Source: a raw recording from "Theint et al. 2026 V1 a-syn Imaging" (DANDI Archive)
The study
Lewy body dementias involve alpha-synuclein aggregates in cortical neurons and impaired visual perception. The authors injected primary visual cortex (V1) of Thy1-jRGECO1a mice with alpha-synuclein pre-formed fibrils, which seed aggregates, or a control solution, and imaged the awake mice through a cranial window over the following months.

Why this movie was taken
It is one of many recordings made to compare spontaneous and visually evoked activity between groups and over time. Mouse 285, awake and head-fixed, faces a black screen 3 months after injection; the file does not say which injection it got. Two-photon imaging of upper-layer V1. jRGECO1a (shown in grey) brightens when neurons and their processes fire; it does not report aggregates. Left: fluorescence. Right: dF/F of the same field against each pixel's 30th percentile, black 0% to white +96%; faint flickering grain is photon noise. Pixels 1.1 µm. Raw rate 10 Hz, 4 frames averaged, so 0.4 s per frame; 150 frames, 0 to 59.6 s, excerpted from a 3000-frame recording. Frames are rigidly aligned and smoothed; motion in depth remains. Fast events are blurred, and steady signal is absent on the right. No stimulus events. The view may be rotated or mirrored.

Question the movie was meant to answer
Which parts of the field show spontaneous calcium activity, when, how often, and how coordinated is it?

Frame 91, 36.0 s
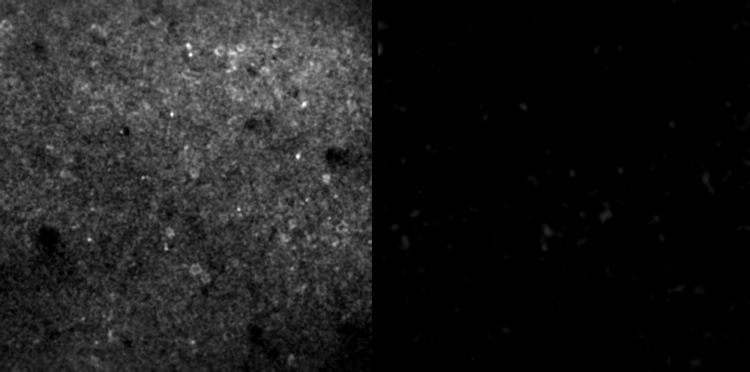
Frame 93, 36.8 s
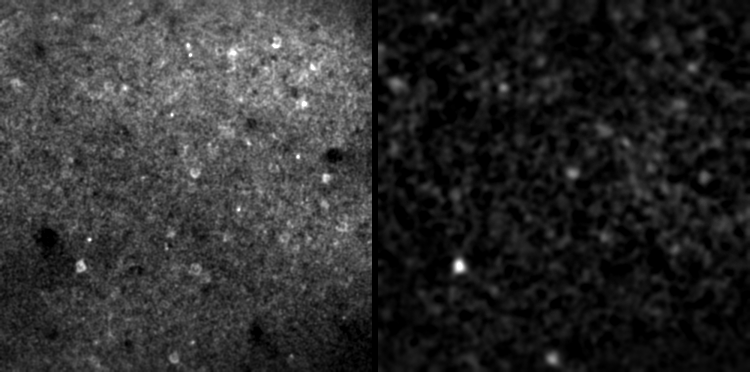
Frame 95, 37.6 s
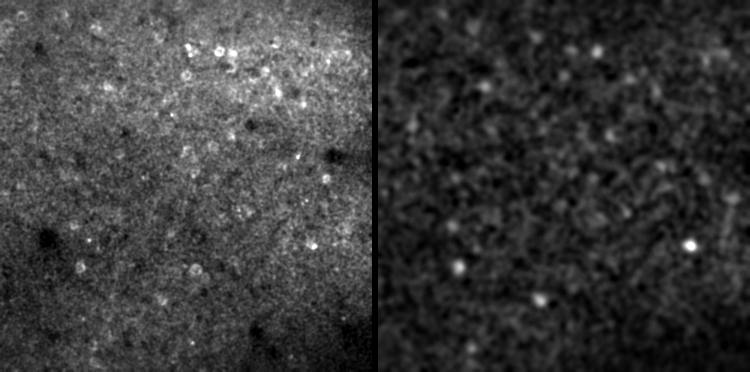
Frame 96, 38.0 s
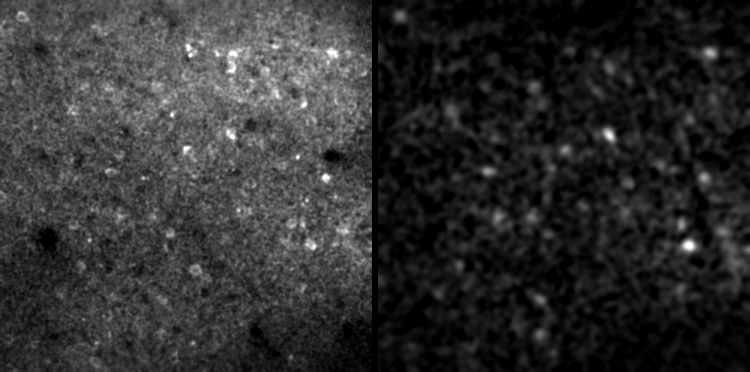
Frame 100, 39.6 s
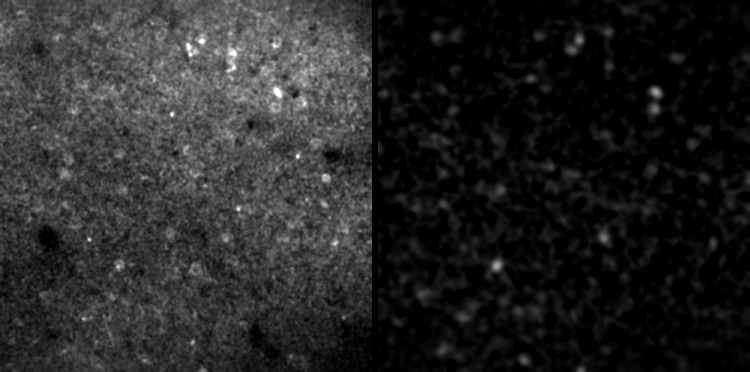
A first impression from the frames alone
The same two distant neurons fire in the same order after two deep lulls. Seen: after the deep lull at 36.0 s the vessel-side neuron fires first (36.4-37.2 s), then the distant neuron is strong at 37.6-38.0 s. After the equally deep lull at 50.4 s the vessel-side neuron again fires first (50.8-51.2 s), and a cell at the same place as that distant neuron is strong at 52.4 s. The notes describe each event but do not link the second cell across them. Inference: recovery from network silence may follow a preferred path, with an excitable cell waking first and a later follower. Against this, the lags differ (about 1.2 s and up to 1.6 s), there are only two repeats, the distant cell also fires at 57.6 s without a clear leader, and recovery from the 20.0 s lull is led by another neuron.

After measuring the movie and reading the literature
Repeated firing order of two neurons, probably chance
After two of four equally deep quiet moments the same two mouse visual-cortex neurons lit up in the same order, but one minute of film with hundreds of active cells cannot tell this from a coincidence noticed afterwards.

The deciding test, whether this order follows lulls across the full 3000-frame recording, cannot be run on this one-minute excerpt. What follows concerns two cells and four lulls in one movie.

Seen. At 36.0 s and 50.4 s the field dims to about 87% of its usual brightness and no detected cell is active. The neuron beside the vessel lights up in the next frame, and a distant neuron follows 1.2 s later, both times. The distant neuron looks like the same soma at 37.6, 52.4 and 57.6 s, although a touching neighbour fires just before it in two of those three events.

Against a preferred restart path. The order follows 2 of 4 comparably deep lulls; after those at 20.0 and 24.0 s neither cell fires. Three of the vessel-side cell's five onsets have no preceding lull, and the distant cell fires once without it. Other spots start in the same frame as the supposed leader. Over the four deepest dips, two ordered pairs are seen against one expected (P=0.33), and none of three other movies passes P<0.05. Pairs with a 1.2 s repeat as rare as this one number 27, against 20±4 by chance; at two other thresholds the counts also sit within chance.

For it. At these two lulls alone, ordered pairs exceed circular shifts at three thresholds (P=0.028 to 0.047; 0.067 in earlier versions). The pair alone gives P=0.007, and the first cell's link to lulls gives P=0.027. None is corrected for choosing this pair and this one of six lull pairs; the other five lull pairs give none at the two stricter thresholds. Repeated lags over the whole clip equal circular-shift chance at the middle threshold but exceed it at the lower and higher ones, so cells here are not fully independent. That may reflect shared activity states; it does not single out this pair or the lulls.

Coincidence noticed afterwards remains the likeliest reading, about 75%. Connection, excitability and cause are untested.

Processing. Averaging four raw frames limits order to 0.4 s steps; it could blur a lag of one frame but is unlikely to create one of three. A single plane hides cells above and below that may lead both. The excerpt limits the deep lulls to four. Part of the dimming may be gain or depth motion, but the cells' flashes are somatic in raw fluorescence.

The nearest opened paper, on repeated sequences in hippocampal slices, worked at 2 ms and found the excess shrinking in wider windows. Nothing new is established here. The source paper could not be read.

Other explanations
(1) A preferred recovery path after silence, with A waking first (about 8%). For: 2 of 2 at the chosen lulls and points (a), (c) above. Against: 0 of 2 at the equally deep lulls; A has 3 of 5 onsets without a preceding lull; B has 1 of 3 without A. (2) A weak A-before-B bias, or a shared arousal or movement drive, not tied to silence (about 15%). For: active-ROI count tracks whole-field brightness (r=0.71); repeated lags in excess at some thresholds. Against: only 2 of 3 B onsets; at z 3 to 3.5 both cells also start in the same frame (frame 80). No behaviour record to test it. (3) Other leaders of B: an ROI at x195,y173 precedes 3 of 3 B onsets and B2 2 of 3; unselected, so only shows that A is not B's best leader. (4) Imaging artefact (about 2%). Cells are ring- or crescent-shaped in raw fluorescence and structure sharpness is unchanged at the lulls. The lull's 12% dimming is nearly uniform, and contrast of bright puncta is unchanged in some and down 10-20% in others, so part of the dip may be gain or depth motion.

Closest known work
Nearest opened: PMC3689151, repeated multineuronal spike sequences in hippocampal CA3 ex vivo, above event-swap surrogates, excess shrinking with wider time windows. Same: repeated order among scattered cells, swap surrogates. Different: 2 ms against 0.4 s resolution, slice against awake V1, no anchoring to silence. Left as new: nothing established; order of two cells after lulls in awake V1 would be the new part if it were real. PMC2599887 (opened): dispute over chance repeats in cortex, with mouse in vivo recordings where chance could not be rejected; intracellular data. PMC8643497 (opened): two-photon imaging of fibril-seeded awake cortex with pairwise correlations against circular shifts; nothing on order after silence in the passages read. PMC3704672 (not opened, opening seen): leader neurons start bursts in cultured cortical networks. PMC8376248 (not opened): stable ensembles in awake visual cortex, not order after lulls.

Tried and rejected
Tested and rejected: a different soma at 52.4 s; unequal lags. Could not be run: full-recording lull detection; following A and B in another movie; behaviour; raw 10 Hz timing. My first claim, that repeated lags in the clip equal chance, held only at z 4.5 with circular shifts (201 v 204±14, P=0.53). At z 3.5 it is 1175 v 1088±36 and at z 5.5 68 v 48±7 (both 0 of 100 surrogates), and time-jitter and 6-s swap nulls lie lower at every threshold (P 0.00-0.11). The excess persists beyond 40 px at z 3.5 and 5.5. Other movies: above the whole-clip swap null in 3 of 3; against circular shifts mixed, P from 0.01 to 0.56. Swap and jitter surrogates lose some events through collisions (about 6 of 559 for swaps), which lowers those nulls somewhat; circular shifts lose none. B2's onsets 13 frames apart (104, 117, 130, 143) were noticed and not tested. Checks failed with script errors and were rerun.

